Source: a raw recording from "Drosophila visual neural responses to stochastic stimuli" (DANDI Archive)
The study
The authors manipulate ion channel expression in single neuron types of the fly's motion-detection circuit and ask how the timing of excitatory and inhibitory inputs bears on speed tuning. T4 cells (light edges) receive excitation from Mi1 and Tm3 and inhibition from Mi4 and CT1.

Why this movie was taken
It is one of many recordings of single cell types, in control and manipulated flies, during visual stimulation; it was not chosen for what it shows and may be uneventful. A living female Drosophila with RNAi against the potassium channel slowpoke in Tm3 was imaged by two-photon microscopy (930 nm) in the optic lobe. The single grey panel shows GCaMP6f in Tm3 axons, brighter when calcium rises. The clip has 195 frames covering 0 to 59.69 s, each an average of 4 raw frames (about 0.31 s, assuming the stated 13 Hz; a conflicting 3 Hz entry is taken as an error), so faster changes are blurred. It is an excerpt (raw frames 4345-5124 of 11577), smoothed, with fixed contrast and apparently prior motion correction. The stimulus at each moment, scale and orientation are not recorded. Horizontal stripes or uniform background flicker are probably stray stimulus light.

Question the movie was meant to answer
Does calcium in Tm3 axons change over time during visual stimulation in this slowpoke RNAi fly, and if so where and how fast?

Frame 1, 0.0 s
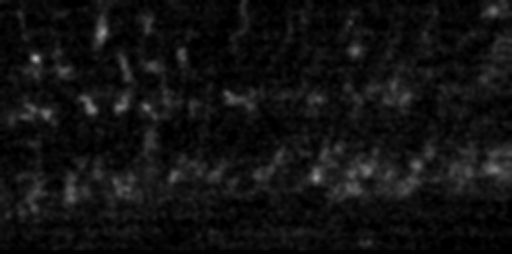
Tm3 neurons carry light-increment signals through the fly's medulla: L1 relays photoreceptor output to their dendrites in the outer layers, and the glutamate it releases there inhibits Tm3, so brightening, which lowers L1's release, helps depolarise it. L1 is not the only source of this sign change: GABA receptors contribute, and ON cells deprived of their own glutamate-gated channel still respond to light (PMC6845231). Tm3's axon runs to the inner medulla, where it excites T4 dendrites alongside Mi1, and on to the lobula. T4 compares this excitation with inhibition from Mi4 and CT1, so the timing of Tm3 output could influence which speeds T4 prefers.

Slowpoke is the BK potassium channel, opened by depolarisation and calcium, and normally helps repolarise the membrane. Knocking it down might enlarge or prolong Tm3's voltage and calcium responses, but this single fly cannot show that without a control.

At this moment, GCaMP6f reports modest, patchy signal in two strata of swellings, one nearly continuous and the other sparser, with thin processes running roughly perpendicular to them. This fits repeated columnar axons with layered arbors, though which neuropil layers these are is uncertain. A few swellings are brighter than their neighbours, but one frame cannot separate higher calcium from more indicator or more membrane in focus. No synchronous response across the array is evident, so I take this as a provisional baseline, with the stimulus unknown.

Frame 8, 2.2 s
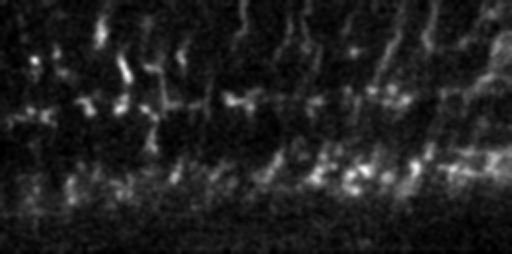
Calcium is now rising across the whole Tm3 array, the first clear response. Through 1.5 s the axons only flickered around the starting level, which supports calling that a baseline. Signal then lifted by 1.8 s and more strongly by 2.2 s, so the climb took roughly 0.6 s. Both strata of swellings and the thin processes leading to them brightened within the same frames, as expected if depolarisation spreads along each axon and opens voltage-gated calcium channels; any lag between strata would be hidden by averaging.

The gain is uneven but shared: swellings at one end typically more than double, while those at the other end typically rise by about half. One upper axon segment there more than doubles too, and the far-edge swellings change least. Neighbouring columns may be seeing different light, or differ in indicator. Brightening in their receptive fields is the probable trigger: the faint display light leaking into the recording changes character by 1.5 s, just before the rise, although the pattern itself is unknown. The dark tissue between strata stays dark, so that leak is not the signal.

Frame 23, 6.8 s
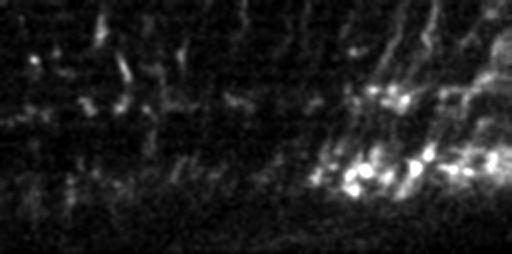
Tm3 calcium dips, rises again in several steps, then the array splits by position. The first response only sags: at 3.1 s the strongly responding end still holds about 60% of its rise, so influx has eased but not stopped. A second rise peaks at 4.0 s and again at 5.2 s along the array, including the axon segments at the weaker end, dips at 5.8 s and resumes by 6.2 s. By 6.8 s the strongly responding end reaches its highest level so far, in both strata and the connecting axons, while most of the other end has dimmed.

Opposite changes within 0.6 s argue against a uniform light artefact, and simultaneous focus shift is less likely to explain them. Because medulla columns map visual space, the two ends probably see different luminance: brightening would relieve glutamatergic inhibition in one group, while dimming may restore it in the other. The leaked display light also changes character near 6.5 s, so the split may mark a switch in the stimulus. Slowpoke's contribution remains undetermined.

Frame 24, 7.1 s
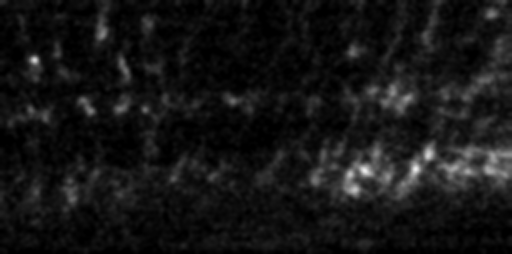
The strongly responding end of the Tm3 array is already losing calcium, about 0.3 s after its peak. Swellings in both strata and the axons between them dim together, shedding nearly 60% of the gain in that time, so influx has probably dropped sharply while pumps and buffers clear the calcium. GCaMP6f's own decay means the true fall could be faster, and the brightest swellings were saturated at 6.8 s, so their loss is underestimated. The stratum with the strongest swellings stays well above the other end, so recovery is incomplete.

Most swellings at the other end fade as well, typically by about a fifth, and its axon segments by more, while the far-edge swellings and isolated upper ones change least. The decline is therefore shared but unequal, which argues against uniform dimming. It follows the change in leaked display light near 6.5 s, so the drive has probably ended with a stimulus switch, letting inhibition return; adaptation could add to it, since Tm3 is known for transient ON responses (PMC6845231). Reduced slowpoke evidently does not prevent a rapid decline here, but whether it slows it needs a control fly.

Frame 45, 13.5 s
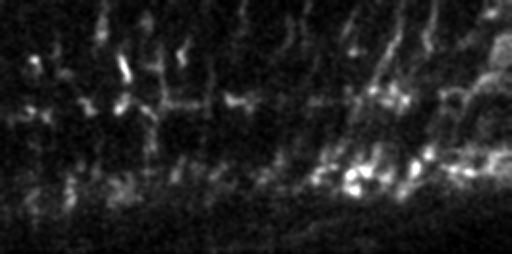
Tm3 axons return to a quiet state, then fire a new calcium response across much of the array. The strongly responding end finishes its decline by 8.0 s, so reduced slowpoke leaves no obvious lingering calcium at this resolution. Both strata then stay low to 12.3 s, apart from a small flicker across the array near 11.7–12.0 s, probably because the light there gives Tm3 little net depolarising drive.

Calcium then climbs in two steps in both strata and their connecting axons: a modest rise from 12.6 s that levels off through 13.2 s, then a jump at 13.5 s that saturates some swellings. The same end dominates again, but this time nearly all swellings and axons at the other end rise too, unlike the opposing changes at 6.8 s. A shared brightening probably relieved L1's inhibition in many columns; the leaked display light had changed character again near 11.7 s. The recurring bias suggests that stronger responsiveness or more indicator contributes, so different local light need not explain all of it. The far-edge swellings, which gain least, argue against a whole-field artefact.

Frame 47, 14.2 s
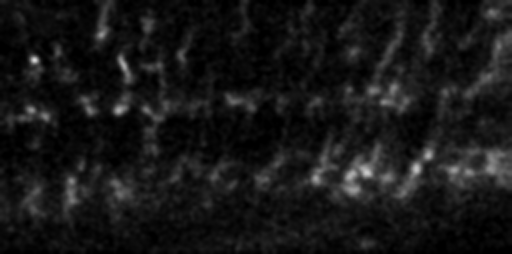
Tm3 axons are shedding the calcium they have just gained, so this response, like the one at 6.8 s, is brief. At the strongly responding end, swellings in both strata and the axons above them dim by 13.8 s and again by 14.2 s. The formerly saturated swellings are now well below the ceiling, though still brighter than most neighbours. Influx has probably fallen while pumps and buffers clear calcium, with GCaMP6f's decay slowing the visible fall.

At the other end, the axons that joined the rise also fade, but one branched axon and its lateral process hold their signal through 13.8 s before dropping. That could reflect light changing later in its column or locally slower clearance. Several swellings there barely change, which argues against whole-field dimming, although a slight focus shift may contribute where fine processes vanish. Returning L1 inhibition or adaptation to sustained light could each end the drive.

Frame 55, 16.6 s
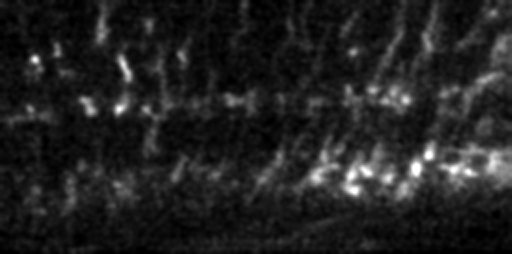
Tm3 axons at the strongly responding end now go through repeated calcium rises instead of settling, so the dip at 14.2 s was a trough within a series. Swellings in both strata jump by 14.5 s, fade by 15.1 s, recover to the same height at 15.4 s and sink to about the 14.2 s level at 16.0 s. By 16.6 s they climb steeply again, most of it within about 0.3 s, saturating some swellings in the stratum farther along the axons.

Fresh rises need fresh influx, so adaptation to one sustained light step cannot explain the sequence, and a second response as large as the first argues against strong fatigue. Fluctuating light, repeatedly lifting and restoring L1's inhibition, is more likely. At the other end, the axon segment and the swelling below it join the pulses, while swellings in the farther stratum gain little at 16.6 s, which again suggests different input or responsiveness by column. With slowpoke reduced, these axons still follow changes about a second apart; any smaller slowing remains untested.

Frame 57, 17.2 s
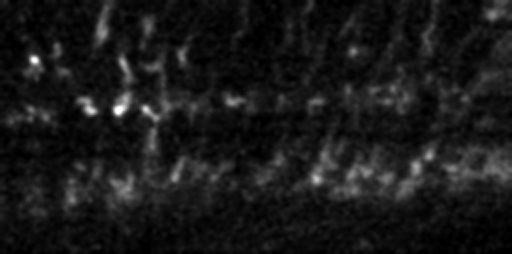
Tm3 axons at the strongly responding end now lose most of the calcium gained at 16.6 s, another brief cycle in the series. Swellings in both strata and the thin axons above them fade together, modestly by 16.9 s and much further by 17.2 s, when about 30% of the rise is left, so influx has probably dropped while pumps and buffers clear calcium. The first loss is underestimated where swellings were saturated. The matching course in axons and swellings gives no sign that thin processes clear calcium faster at this resolution.

The other end does not follow as one. Its upper axon segment stays high at 16.9 s and dims only by 17.2 s, but the swelling below it brightens and holds, an isolated upper swelling brightens, the neighbouring branch barely changes, and farther-stratum swellings are mixed. These opposing changes argue against a whole-field light artefact and suggest that some of those columns receive brightening later, or still have L1's inhibition relieved. With slowpoke reduced, the large calcium signal still collapses within about 0.6 s.

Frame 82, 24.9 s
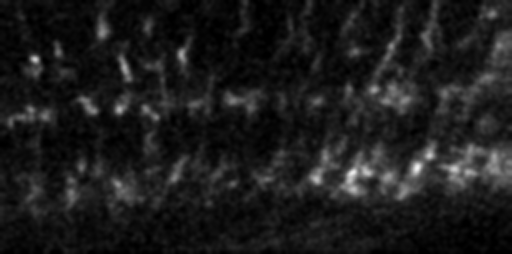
Tm3 axons drop into a second quiet state, then calcium builds again in pulses, mainly at the strongly responding end. By 18.5 s the columns that were still bright at the other end have faded too, so their response outlasted its neighbours' only briefly. Both strata stay low through 20.9 s, probably because the light gives Tm3 little net drive. One upper swelling at the weaker end stays bright, which argues against lost focus and suggests that it holds more indicator or resting calcium.

From 21.5 s the strongly responding end rises in both strata and in the thin axons above them, within about 0.3 s of another change in the leaked display light. It reaches a first peak at 22.8 s, falls most of the way back at 24.0 s, and is higher again at 24.9 s. The calcium must have been renewed by fresh influx, so this is a series of modest cycles, not one sustained climb. At the other end, the axon segment peaks near 23.1 s and dips with its neighbours at 24.0 s, so some drive is shared, although most swellings there change modestly.

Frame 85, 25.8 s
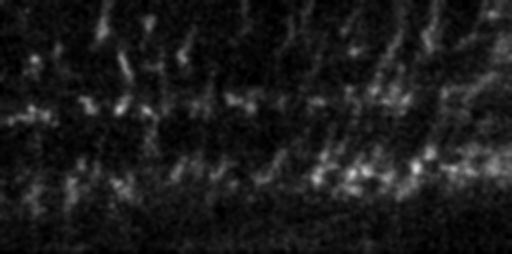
Tm3 axons at the strongly responding end reach a peak at 25.2 s and then lose calcium, ending the rise seen at 24.9 s. Swellings in the farther stratum saturate at the peak and fall steeply by 25.5 s, losing about half of their gain. They then change little by 25.8 s, still above most of the other end. Calcium influx has therefore probably dropped quickly but not stopped, or the remaining calcium is clearing more slowly. Steady swellings elsewhere keep their outlines at 25.5 s, so a focus shift is unlikely to account for the fall.

The nearer stratum and the axons above follow in the same frames, with a similar proportional loss. At the other end, axons, branches and many swellings also brighten at 25.2 s and have mostly faded by 25.5 s, while the far-edge swellings change little at first, so the drive was largely shared. Returning L1 inhibition is the likely cause of the decline, although adaptation remains possible. The fast drop favours a peak riding on raised calcium.

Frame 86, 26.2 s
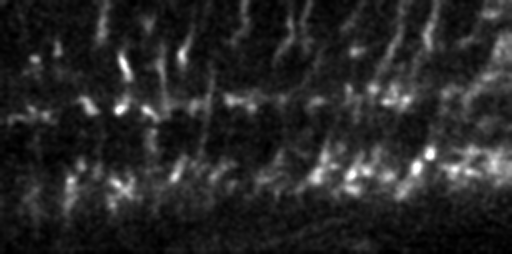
Tm3 calcium rises again across almost the whole array within about 0.3 s, so the low level at 25.8 s was a trough between responses. At the strongly responding end, swellings in both strata and their axons gain about half together, and a neighbouring pair in the farther stratum reaches saturation. Several axons entering from above strengthen too. Renewed depolarisation, probably from brightening that relieves L1's inhibition, would open calcium channels along these axons.

The other end joins at least as strongly in proportion: the axon segment and its branched neighbour nearly double, and a thin process now spans the gap between strata, as expected if calcium rises along whole axons. The far-edge swellings hardly change, and the tissue around the array does not brighten, which argues against a uniform light artefact. The unmodulated swellings are no sharper than before, so a focus or motion change is unlikely to explain the rise. This is one of the most widely shared responses so far, so many columns probably received the same light increment, in contrast to the opposing changes at 6.8 and 17.2 s.

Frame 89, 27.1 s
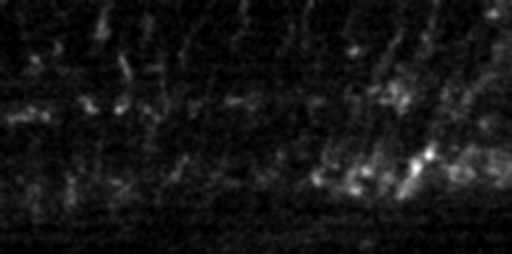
Tm3 axons lose calcium across most of the array, but unevenly, so the response at 26.2 s ends in some columns while others keep theirs. At the weaker end, swellings, axon segments and the thin processes between strata fade stepwise over about 0.9 s. Many keep their outlines as they dim, which favours falling calcium over lost focus. Influx has probably dropped as L1's inhibition returns, or as the response adapts, with pumps and GCaMP6f's decay setting the visible pace; the leaked display light switches character near 26.2 s, so the end of a stimulus period is the likelier cause.

At the strongly responding end, the axons and most swellings weaken too, yet the neighbouring pair in the farther stratum stays near the ceiling and its adjoining process remains bright. That column is probably still being driven, or clears calcium more slowly. The far-edge swellings of the weaker end fade least, arguing against uniform dimming. Slowpoke knockdown might prolong such signals, but the rapid declines seen earlier at this end make local input equally plausible.

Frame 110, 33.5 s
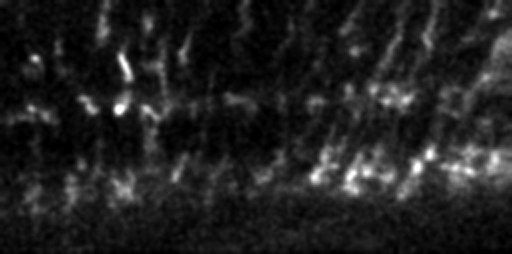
Tm3 axons enter a third quiet state, then mount one of their broadest calcium responses so far. The column that was still bright at 27.1 s has lost its signal by 28.3 s, so its lag was short and points to later local input or modestly slower clearance, not lasting calcium retention. Both strata stay low at the strongly responding end in the moments seen through 31.4 s, while one axon segment at the other end fluctuates, perhaps with its own local input.

By 32.6 s calcium is rising in the farther stratum and upper axons of the strongly responding end, and by 33.5 s both strata are bright there. At the other end that axon segment and the swelling below it reach the ceiling, and its branched neighbour brightens, so a shared light increment probably relieved L1's inhibition across many columns. The nearly unchanged swellings at the far edge argue against uniform stray light, although a faint glow beyond the farther stratum and sharper outlines suggest that background or focus adds a little.

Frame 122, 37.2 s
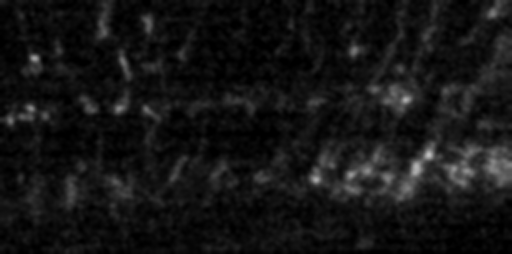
Tm3 axons hold calcium high for about three seconds, though not evenly, then lose it in a staggered decline. At the strongly responding end, swellings in both strata crest at 33.8 s, dip at 34.5 s and strengthen to a peak near 35.4 s, with several saturated in the farther stratum. They ease by 36.0 s, dip at 36.3 s, recover briefly at 36.6 s, then fall through 37.2 s to near baseline by 37.8 s. This outlasts the brief cycles around 14–17 s, and the dips show that depolarising drive was probably renewed several times and not simply prolonged, so adaptation did not quickly end it.

The other end leads the decline: its bright axon segment and branched neighbour weaken by 36.0 s, and the swelling below follows by 36.6 s. Columns there probably lost their light increment first, restoring L1's inhibition. The leaked display light changes character around 36.3–37.2 s, so the final collapse fits the end of a stimulus period. Far-edge swellings fade least, arguing against purely uniform dimming. Slowpoke knockdown could prolong the response, yet the late collapse fits loss of input at least as well.

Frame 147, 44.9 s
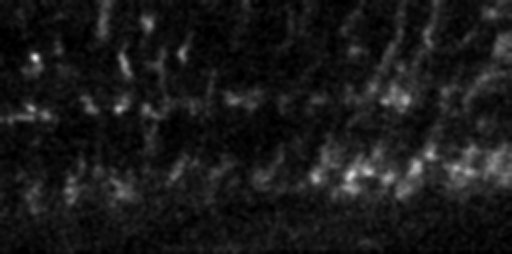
Tm3 axons pass through a fourth quiet state and then respond again. The strongly responding end loses its remaining calcium by 38.5 s and stays low through 41.2 s, so the slower response before it left no lasting calcium load. Calcium rises from 41.8 s and then comes in pulses, near 42.8, 43.7 and 44.6 s, the second being the largest, when farther-stratum swellings saturate; by 44.9 s it has partly fallen.

At the other end, the axon segment and the swelling below it broadly follow the same rise and fall, whereas a small upper branch and a far-edge swelling are brighter at 44.9 s than at 43.7 s, which suggests different local input.

Active periods have now begun near 2, 13, 22, 32 and 42 s, each lasting about 5–6 s before a similar quiet period. This regularity probably reflects stimulus epochs roughly 10 s apart, with the faster cycles inside them following changing light. The leaked display light supports this, because its character alternates about every 5 s in step with the calcium, so an intrinsic rhythm is unlikely even though the pattern shown is not recorded.

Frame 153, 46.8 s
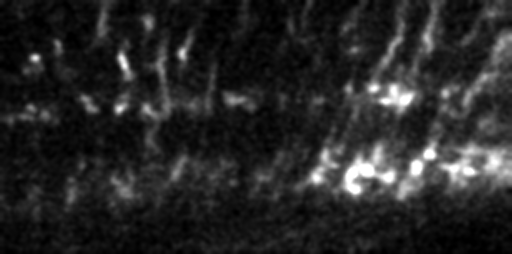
Tm3 axons at the strongly responding end produce one of their steepest calcium rises so far, so the decline at 44.9 s was a dip within this active period, not its end. A smaller pulse comes first: swellings in both strata and several axons brighten by 45.2 s and fall back by 45.5 s. Calcium then stays fairly low, edges up at 46.5 s and surges by 46.8 s. Swellings in both strata now saturate and their axons strengthen within the same frame, consistent with a strong depolarisation reaching the whole visible length of each axon, probably as a light increment relieves L1's inhibition.

At the other end, an axon segment and its branched neighbour also brighten, while most farther-stratum swellings stay weak and some far-edge swellings are slightly dimmer than at 44.9 s. That argues against uniform light, and the little-changing swellings there are no sharper than before, so focus is unlikely to explain the surge. Reduced slowpoke could enlarge such a surge, but stronger input would look the same.

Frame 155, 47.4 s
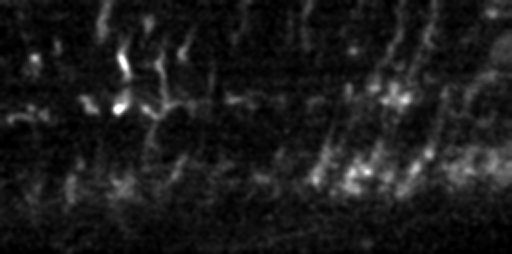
Tm3 axons at the strongly responding end lose most of the calcium gained in the 46.8 s surge, making it another brief pulse. Swellings in both strata and the axons above them fade by about a third by 47.1 s and much further by 47.4 s, though saturation hides part of the first loss. Influx has probably dropped as L1's inhibition returned, leaving pumps and buffers to clear the calcium. The leaked display light switches character around 47 s, so the surge probably closes a stimulus period.

At the other end, the axon segment brightens further at 47.1 s and stays bright, while the swelling below it climbs to the ceiling, and farther-stratum swellings mostly hold. These columns probably receive their light increment later. A focus change alone would not explain such opposite changes.

The surge, collapse and lagging end closely resemble 16.6–17.2 s, about 30 s earlier, and the earlier pulses of the two active periods line up at the same interval. A repeated stimulus sequence could explain this, making an intrinsic rhythm less likely, but two examples are not proof.

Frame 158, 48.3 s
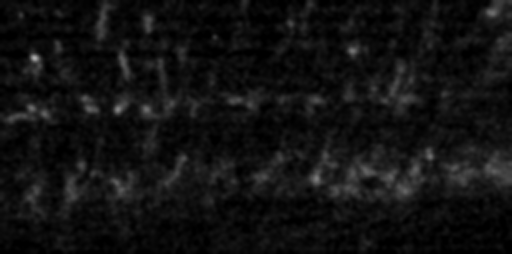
Tm3 axons now clear calcium at both ends of the array, probably entering a fifth quiet state. The strongly responding end was already falling. Its swellings in both strata lose much of their remaining signal by 47.7 s and progressively less by 48.3 s, as expected when influx stays low and pumps, buffers and GCaMP6f's decay set the pace.

At the other end, the bright axon segment and the swelling below it hold at 47.7 s, then drop sharply by 48.0 s and again by 48.3 s, with their branched neighbour fading too. Their drive therefore probably ended a few tenths of a second later, in line with later local light and L1's inhibition returning column by column. Far-edge swellings and isolated upper ones barely change, arguing against uniform dimming, though slight focus shifts alter some thin processes.

This staggered ending matches the fade by 18.5 s and the roughly 5 s active periods, strengthening the case for a repeated stimulus. Slowpoke knockdown leaves no obvious lingering calcium.

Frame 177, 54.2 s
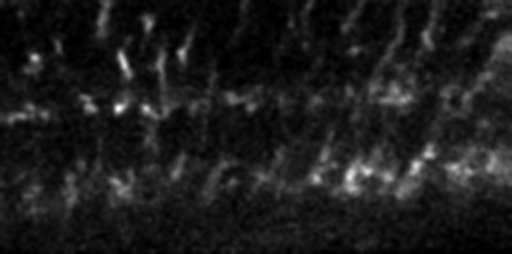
Tm3 axons complete the fifth quiet state and begin a sixth active period. Both strata at the strongly responding end stay low through 51.4 s, so no calcium lingers from the last response. Activity then returns in small pulses: a slight rise at 51.7 s, when the leaked display light changes character again, a brief larger one at 52.6 s that is gone by 52.9 s, another near 53.5 s, and the strongest at 54.2 s. The nearer stratum and the axons entering from above follow the same course. The calcium falls back between pulses, so drive is being renewed, not accumulating steadily.

At the other end, one axon segment brightens on its own at 50.2–50.8 s, joins the pulse at 52.6 s, dims, then rises with its branched neighbour by 54.2 s. An isolated upper swelling instead dims slowly after 53.2 s and the far-edge swellings change least, so a uniform artefact is unlikely.

The onset near 52 s fits the roughly 10 s schedule. The pulsed start resembles that at 21.5–24.9 s, but other active periods match about as well, so it adds little to the case for a 30 s repeat.

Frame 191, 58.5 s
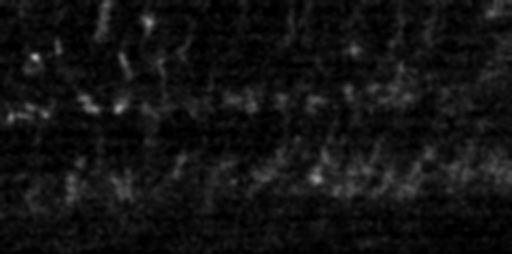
Tm3 axons fire repeated strong calcium pulses for about two seconds, then collapse into a sixth quiet state. Both ends rise together at 54.8 s, when farther-stratum swellings saturate at the strongly responding end and an axon segment and the swelling below it do so at the other. Both fall back by 55.4 s and recover by 56.0 s. After that the other end fades, while the strongly responding end dips at 56.3 s, reaches its highest level at 56.6 s and then loses nearly all of its signal in both strata and axons by 57.8 s. Depolarising drive was probably renewed pulse by pulse and lasted longest in those columns, until L1's inhibition returned; the leaked display light switches again near 56.6–57.2 s, so the stimulus period probably ended then. Isolated upper swellings remain visible, arguing against wholesale defocus.

This raised period and staggered ending resemble 33.5–37.2 s, about 20 s earlier, more than the cycles at 25–27 s, which weakens my claim of a fixed 30 s repeat. Similar epochs in irregular order would fit better. Even with slowpoke reduced, little calcium lingers after the drive ends.

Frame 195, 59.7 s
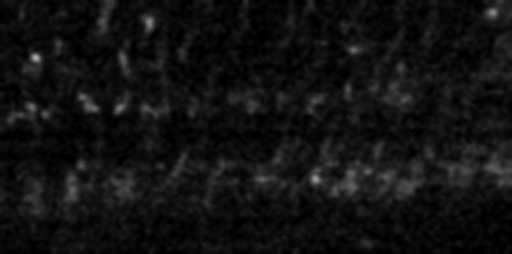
Tm3 axons stay in the sixth quiet state to the end of the clip. At the strongly responding end, swellings in both strata remain low and only flicker, so the collapse by 57.8 s was a lasting return toward baseline and not another trough. L1's inhibition probably keeps depolarising drive small there.

At the other end, the familiar axon segment and the swelling below it brighten slightly at 58.8 s, then dim by 59.4 s while their neighbours barely follow. This could be a small local input, but it is little larger than the flicker. Isolated upper swellings hold their signal through the quiet, fitting more indicator or higher resting calcium in them.

Overall, calcium in these axons does change: it rises and falls within about a second, in roughly 5 s active periods, and most strongly at one end. Reduced slowpoke leaves that cycling intact, but whether it alters speed or size needs control flies and the stimulus record.

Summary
Tm3 neurons carry light-increment signals to the inner medulla, where they excite T4. Brightening reduces glutamate release from L1, helping to relieve inhibition of Tm3, although other inhibitory inputs share this job (PMC6845231); depolarisation then admits calcium, which pumps and buffers clear.

Tm3 calcium began low, rose by 1.8–2.2 s and alternated between active periods, beginning near 2, 13, 22, 32, 42 and 52 s and lasting about 5–6 s, and quiet states. Every active period was a train of pulses roughly a second apart, as at 13.5–17.2 s and 54.2–57.2 s; the longest raised stretch, 32.9–36.6 s, also dipped partway. One end of the array usually responded most, with both strata and their connecting axons rising together, as at 46.8 s. The other end joined, usually more weakly, and sometimes faded earlier or later. By 59.7 s calcium was again near its starting level.

The schedule very probably reflects stimulus epochs: faint leaked display light changes character about every 5 s in step with the calcium. What was shown is not recorded. Slowpoke knockdown left no obvious lingering calcium.

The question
Calcium in these Tm3 axons does change, and the movie shows this clearly; it answers the question largely, because the link to visual stimulation rests on the matching switches in leaked display light and not on a stimulus record. The display light has a similar 10 s cycle in a control fly and in another knockdown fly of the same study. Changes occur in both strata and connecting axons, most strongly at one end, where the farther stratum reaches over three times its quiet level at its peaks; the far-edge and isolated upper swellings at the other end barely follow. Fast rises take about 0.3–0.6 s (1.5–2.2, 16.3–16.6, 46.5–46.8 s). Falls leave about 25–40% of the rise after 0.6 s (6.8–7.4, 16.6–17.2, 46.8–47.4 s), though some are slower (26.2–27.1 s). Averaging, GCaMP6f kinetics and saturation limit these speeds. Opposite changes between columns (6.8, 17.2, 47.4 s) argue against a uniform artefact, and frame alignment and the sharpness of little-changing swellings give no sign that focus drives the main responses. Slowpoke's effect cannot be judged without matched controls.

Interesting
1. Columns at the two ends end their responses at different times: the weaker end lagged at 17.2 and 47.4 s but led near 6.8, 36 and 56 s. This could reflect patterns crossing the visual map in different directions. The two lagging cases lie 30 s apart in active periods with matching pulses, so the same pattern may have been shown twice. The staggering is fairly certain, its cause is not. Map each column's receptive field and align traces to the stimulus.

2. One end responds more strongly throughout, even relative to its own quiet level, while isolated upper swellings stay bright with little modulation. More indicator alone would not change the relative response, so columns may differ in responsiveness, knockdown, health or stimulus coverage. The bias is clear, its origin unknown. Present full-field flashes, normalise to a co-expressed calcium-insensitive marker and measure slowpoke cell by cell.

3. The last strong pulse of several active periods falls within about 0.3 s of the switch in display light (6.8, 16.6, 26.2, 46.8, 56.6 s) and is followed by collapse. It could be a response to the switch itself, for instance a dark pattern returning to a brighter screen, or simply the last stimulus fluctuation. I am sure of the timing but not of the cause. Compare control and knockdown flies during light steps of each sign, using faster imaging and a voltage indicator.

